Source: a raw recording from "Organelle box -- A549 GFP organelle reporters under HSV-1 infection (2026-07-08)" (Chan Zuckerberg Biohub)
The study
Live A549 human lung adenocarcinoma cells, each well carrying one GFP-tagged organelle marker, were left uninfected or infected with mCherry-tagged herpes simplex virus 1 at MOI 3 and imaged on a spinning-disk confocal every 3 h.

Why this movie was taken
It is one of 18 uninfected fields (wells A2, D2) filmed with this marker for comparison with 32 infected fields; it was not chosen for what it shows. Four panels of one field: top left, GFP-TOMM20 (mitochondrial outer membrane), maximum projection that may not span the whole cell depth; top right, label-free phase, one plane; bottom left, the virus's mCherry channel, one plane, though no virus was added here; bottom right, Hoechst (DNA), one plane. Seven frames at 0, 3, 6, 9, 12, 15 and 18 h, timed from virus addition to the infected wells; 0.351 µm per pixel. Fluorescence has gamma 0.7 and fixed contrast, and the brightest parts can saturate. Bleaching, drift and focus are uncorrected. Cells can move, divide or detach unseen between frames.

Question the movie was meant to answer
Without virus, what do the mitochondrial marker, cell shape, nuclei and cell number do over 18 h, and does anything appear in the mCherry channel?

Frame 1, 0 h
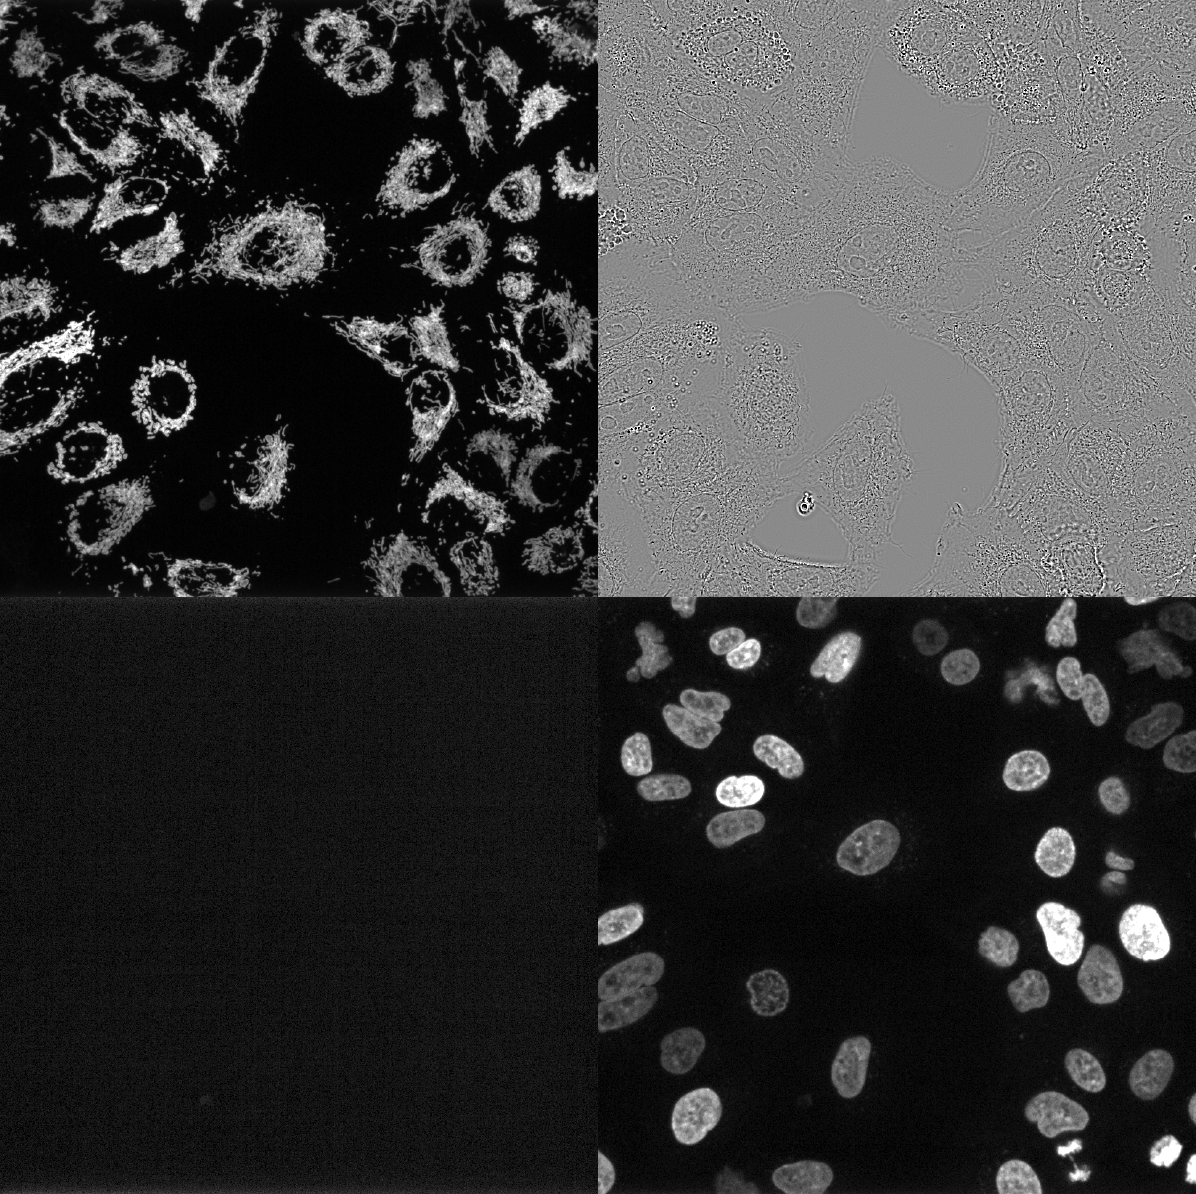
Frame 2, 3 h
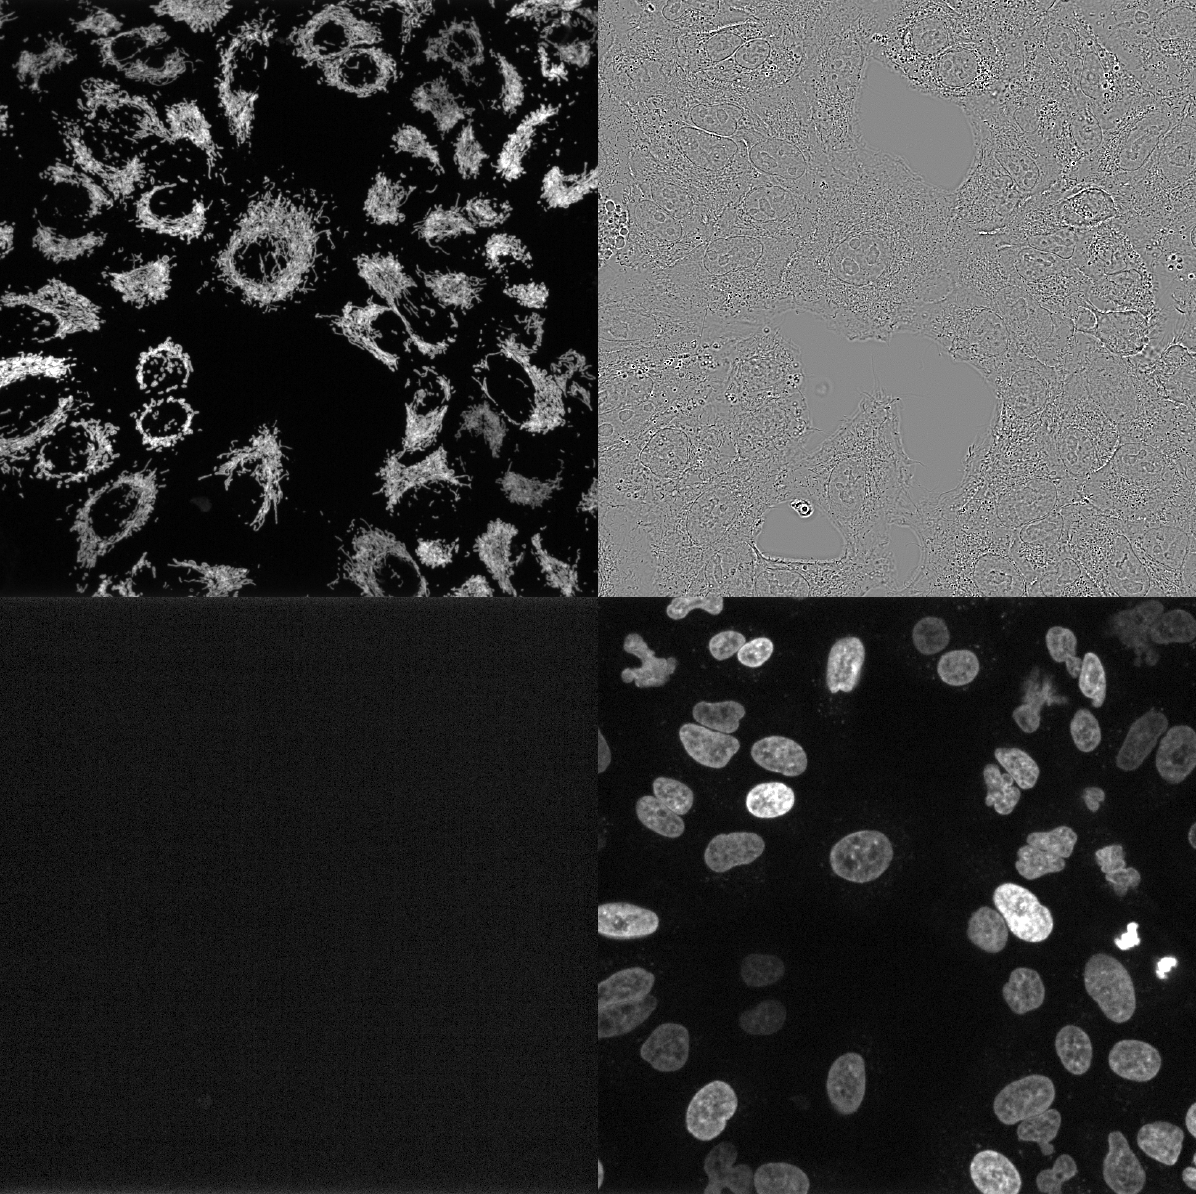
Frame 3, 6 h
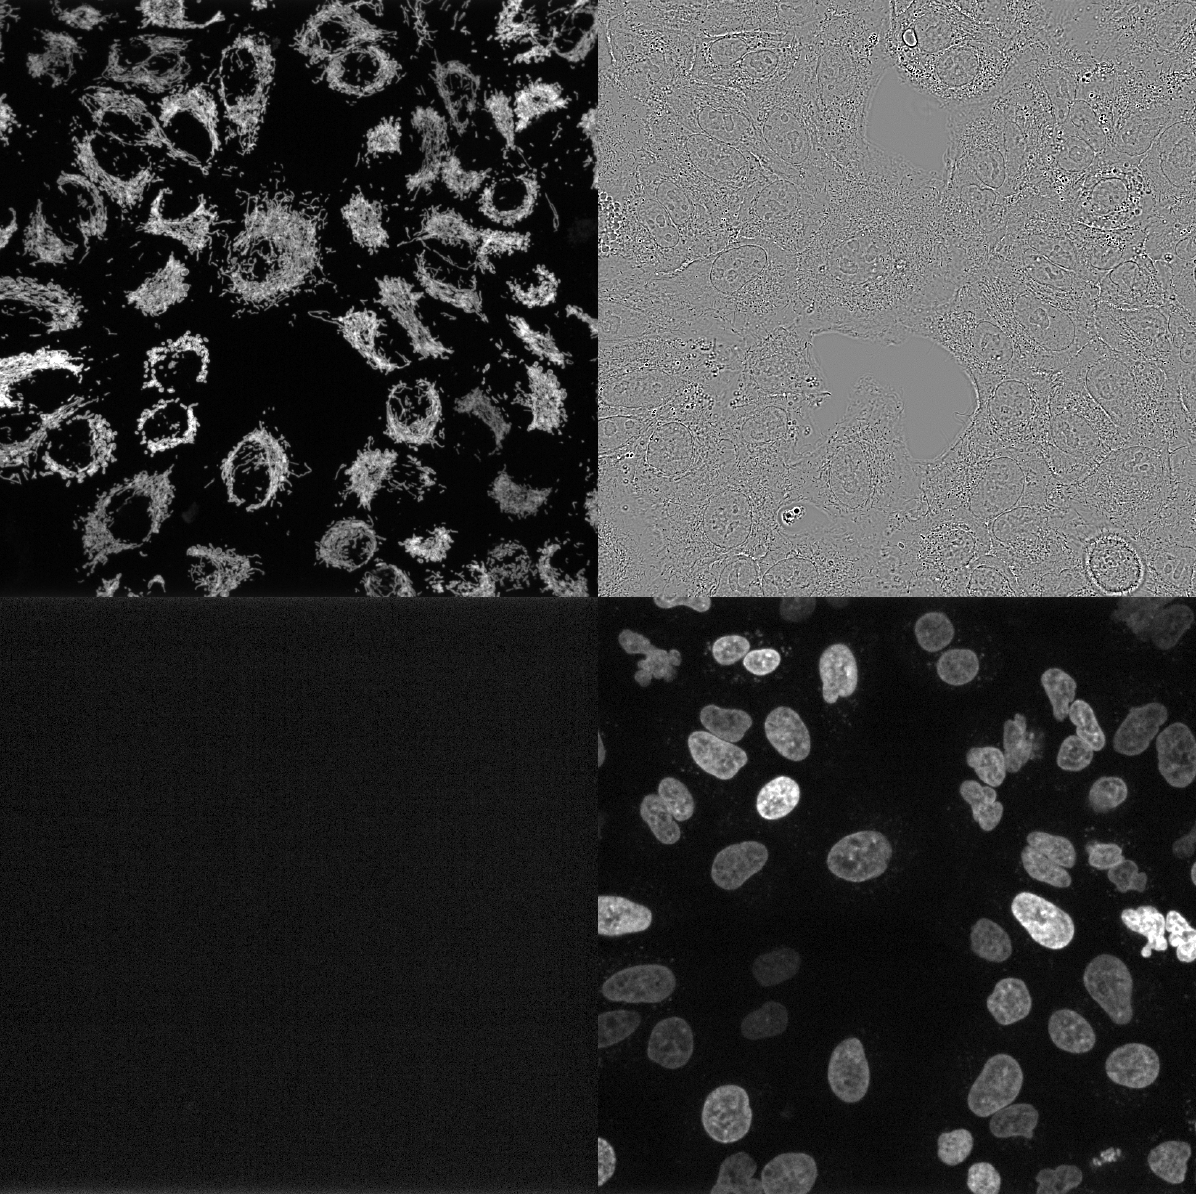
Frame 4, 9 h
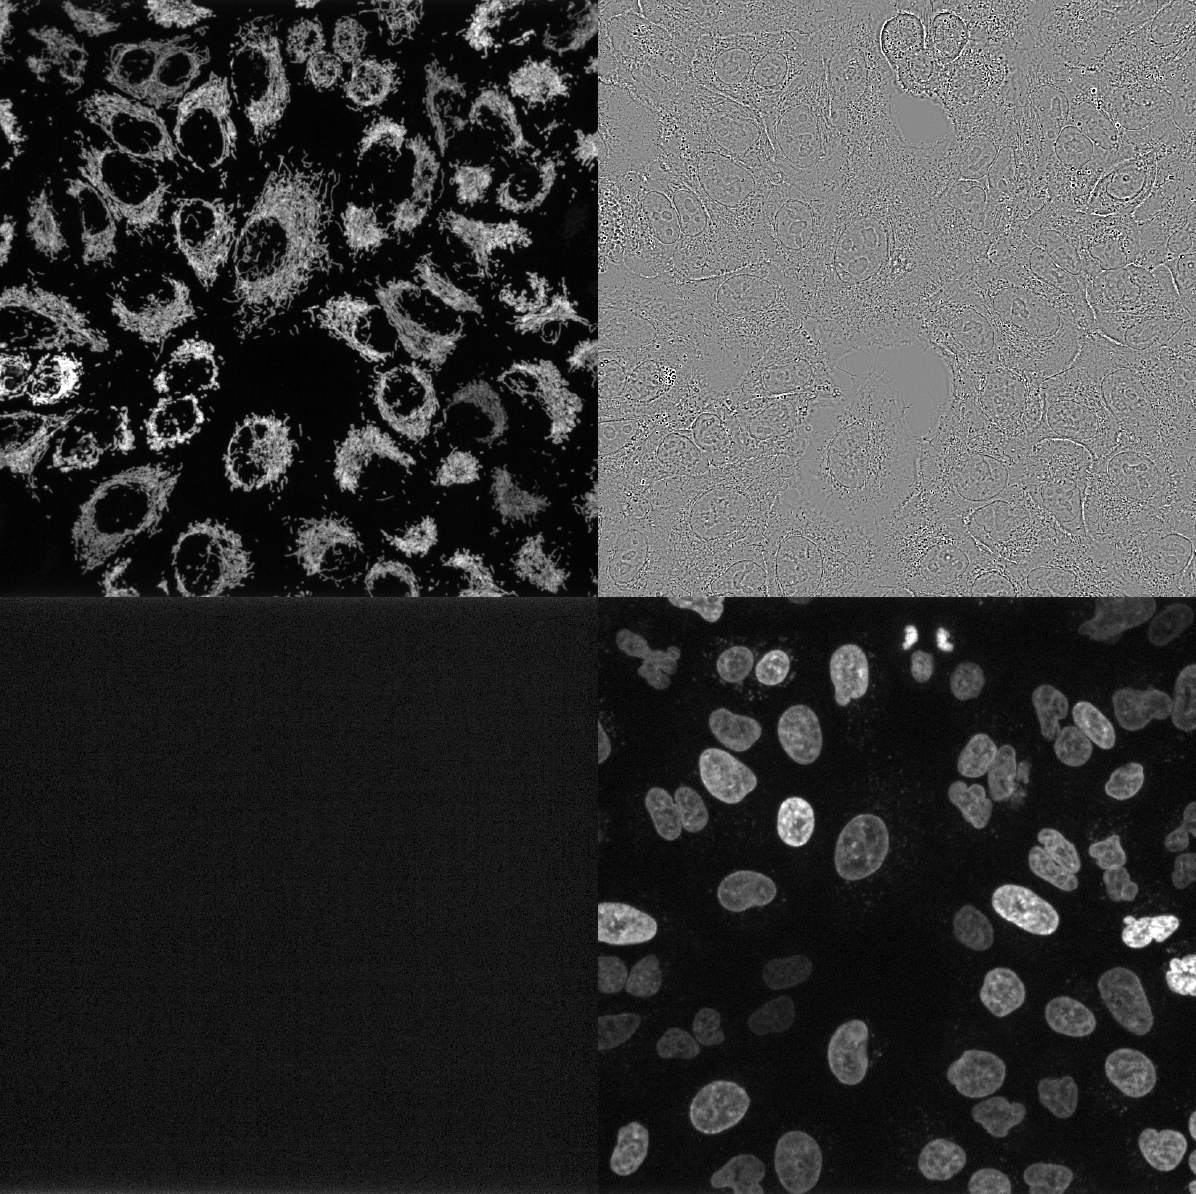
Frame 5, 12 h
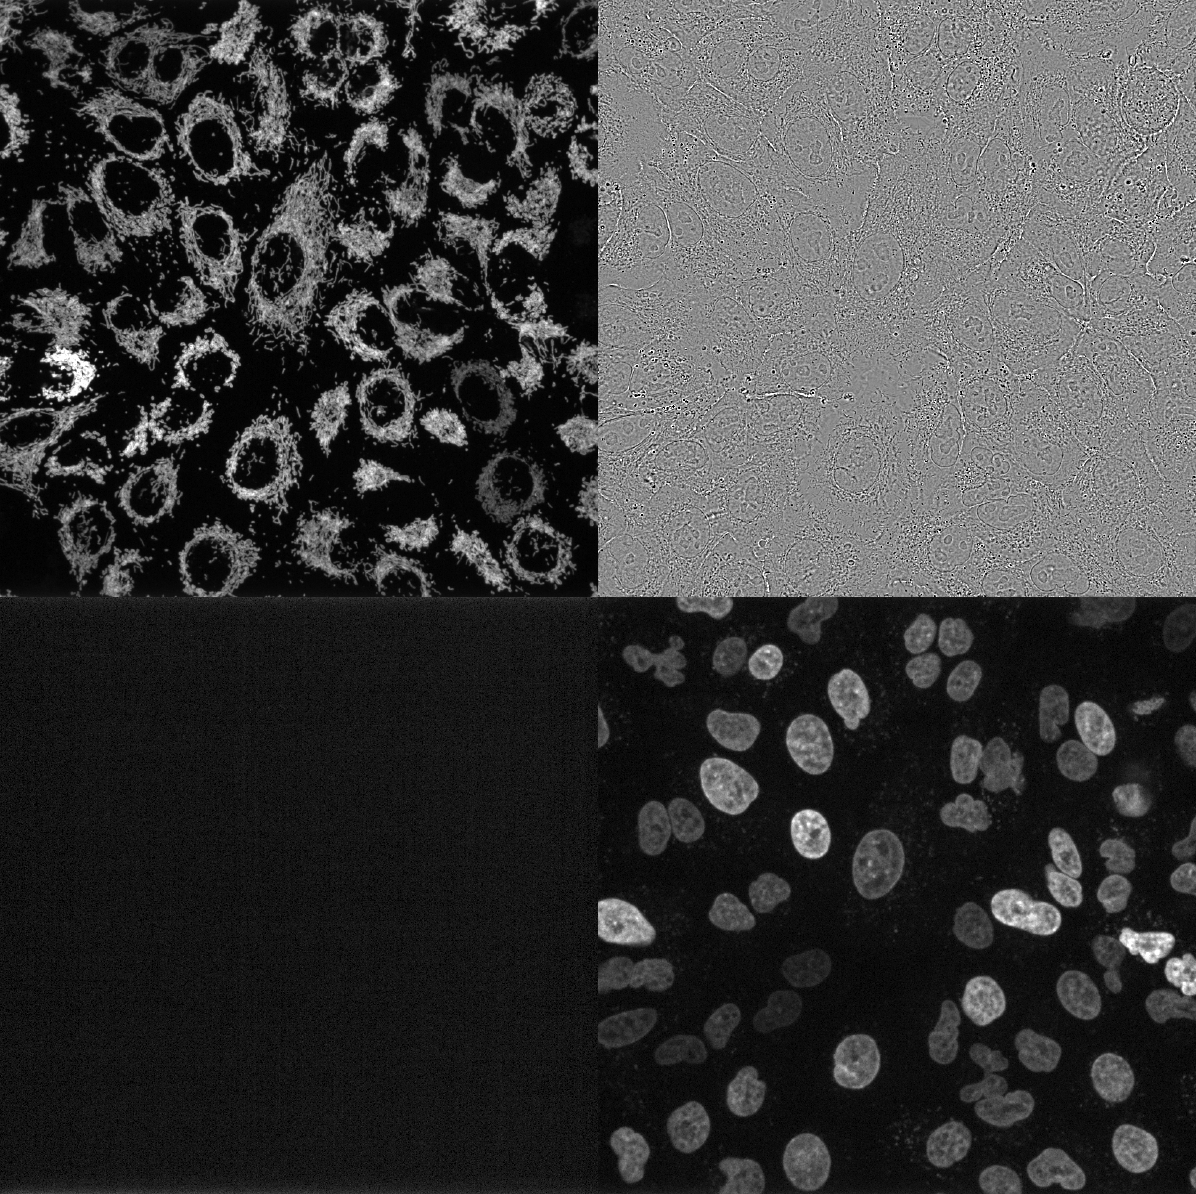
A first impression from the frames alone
A local group of cells keeps beaded, sometimes hollow mitochondria across a division and for 15 h afterwards. Seen: the pair born between 0 and 3 h carries round TOMM20 beads and short rods, some with hollow centres, through 18 h. The neighbour is beaded from 0 h, and its daughters stay beaded. Cells born later at the lower left and lower centre already carry threads within one 3 h step. Known: mitochondria normally re-fuse as division ends, so mitotic fission should not last this long. Inference: low fusion (OPA1 processing, mitofusin loss), depolarisation or marker overexpression is maintained or inherited in this patch. Because the patch is present at 0 h, accumulated imaging light during this movie did not start it.

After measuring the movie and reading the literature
Two neighbouring cell families keep beaded mitochondria
In untreated lung cancer cells, two neighbouring families kept short, fat mitochondria for hours after dividing, which none of seven other followed divisions did for as long, but this is one patch and its cause is untested.

Two adjacent cells left of the gap carry short, fat, sometimes hollow-looking TOMM20 beads at 0 h while neighbours carry threads. One divides before 3 h, the other between 6 and 9 h, and their four daughters look beaded to 18 h.

The tests that limit this come first. Shape is not generally inherited here: in 20 other divisions accepted by eye, parent and daughter scores are unrelated (rho 0.06), and sisters are only weakly alike (p 0.07). In the patch itself, only one of the two founders measures as beaded before division; the other scores 0.52 at 0 h, probably already entering mitosis. The first pair is back to ordinary line retention by 18 h. The shift is modest, 0.789 against 0.823, and isolated-object length does not separate the patch.

What survives is persistence after division. Both families average a score of at least 0.65 for three consecutive frames; none of seven other divisions followed that long does, though two come close at 0.62 and 0.63. Because the patch was picked for its look, this is a description, not a significance test. Mitochondria normally stay fragmented only until mitotic exit. A division caught at 9 h shows threads by eye at 12 h, although its group's score falls below average only at 15-18 h. Unfinished mitotic recovery is thus a poor account of 9-15 h of beading.

Beaded or hollow-ended cells also occur in two of three other uninfected movies, but none shows a second such patch. Across all four movies shape scores outside the patch correlate over 3 h (rho 0.32-0.44) and less reliably later. The best reading is an extreme case of ordinary variation lasting hours. I withdraw the wider claim that relatives share shape.

Both families also have unusually dim Hoechst from 0 h (ranks 5 and 4 of 44). This might mark a shared state or kinship, or reflect dye handling or nuclear height in a single plane.

Could processing have made it? Gamma, averaging or focus should affect neighbours alike, and they are thready. Maximum projection could contribute, because sparse cells show organelles singly and end-on tubules can look round. The archive's stacks would test this.

Seen: beads, their duration, dim Hoechst. Untested: low fusion, OPA1, depolarisation, swelling, genotype. Hollowness is expected of an outer-membrane marker on a wide organelle. The nearest paper opened, PMC3001896, links variation in mitochondrial mass, not shape, to division.

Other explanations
1. A distinct lasting state (low fusion, OPA1 or mitofusin loss, mtDNA defect), about 20%. For: 2 of 2 families against 0 of 7 divisions; shared dim Hoechst. Against: P's drift; P not measurably beaded before mitosis; mechanism untested.

2. Sparse, spread cells beside a gap, where maximum projection shows organelles singly while tubules overlap or look end-on elsewhere, about 12%. For: patch cells are thin rings; a check found no clear length difference. Against: the cell across the gap is thready, and beading outlasts gap closure. The stacks could decide; not available here.

3. Reporter dose, about 8%. For: focal GFP 0.44 against 0.36; in field_A_2_1 S rises with GFP (rho 0.40). Against: rho is -0.13, -0.19 and -0.12 in the other three; a much brighter cell shows threads at 0-3 h.

4. Mitotic fission not yet reversed, about 4%. Likely explains P at 0 h. Against: N is beaded 6 h before dividing, and daughters for 9-15 h.

5. Focus, saturation, light dose or infection, about 1%. Against: sharp thready neighbours; present at 0 h; mCherry at 9 h 19.9 against 21.3 grey levels for the panel.

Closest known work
Nearest opened: PMC3001896 (passages). Untreated human cells vary in mitochondrial content, partly through uneven partition at division. Same: variation linked to division. Differs: mass, not shape. Left as new: one patch of two families whose shape stays unusual for 9-15 h after division.

PMC3954829 (passages): in U2OS, mitochondria fragment about 40 min before daughters form, in all 15 divisions followed. Same: the mitotic baseline. Differs: no lasting fragmentation.

PMC4441460 (passages): fragmented from late G2 to mitotic exit; mitofusin depletion alters the cycle (Drosophila). Same: expected end of fragmentation. Differs: engineered loss.

PMC5762872 (passages): uncoupled mitochondria become globular and ring-like within 10 min of CCCP. Same: appearance. Differs: drug; no potential measured here.

PMC8301041 (passages): Tom20 gradients form straight after division in Vero cells. Same: marker. Differs: gradients.

PMC6000669 (not opened): about 5.9% of A549 cells are Hoechst-low side population; a lead only.

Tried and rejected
General inheritance of shape at division: parent-daughter rho 0.06, n = 20; sisters p 0.07 and p 0.33 in the unfiltered set. Automatic division finding gave 33 candidates; about a third were split nuclei or doubtful, and it found P's division but missed N's, so it undercounts. I accepted divisions by eye, not blind. General clustering by position: nearest-neighbour rho -0.52 to 0.53. GFP as a general predictor: sign changes. Dim Hoechst as a general predictor: inconsistent. Isolated-object length: no separation. First blob score: too noisy. Shuffled crops: focal cells recognisable, so not blind. The four-feature score also marks some dense clumps as beaded. Nearest-nucleus tracking at 3 h may mislink. Searches 13, 22, 27 and 29 found no paper following shape by family; not proof of absence.

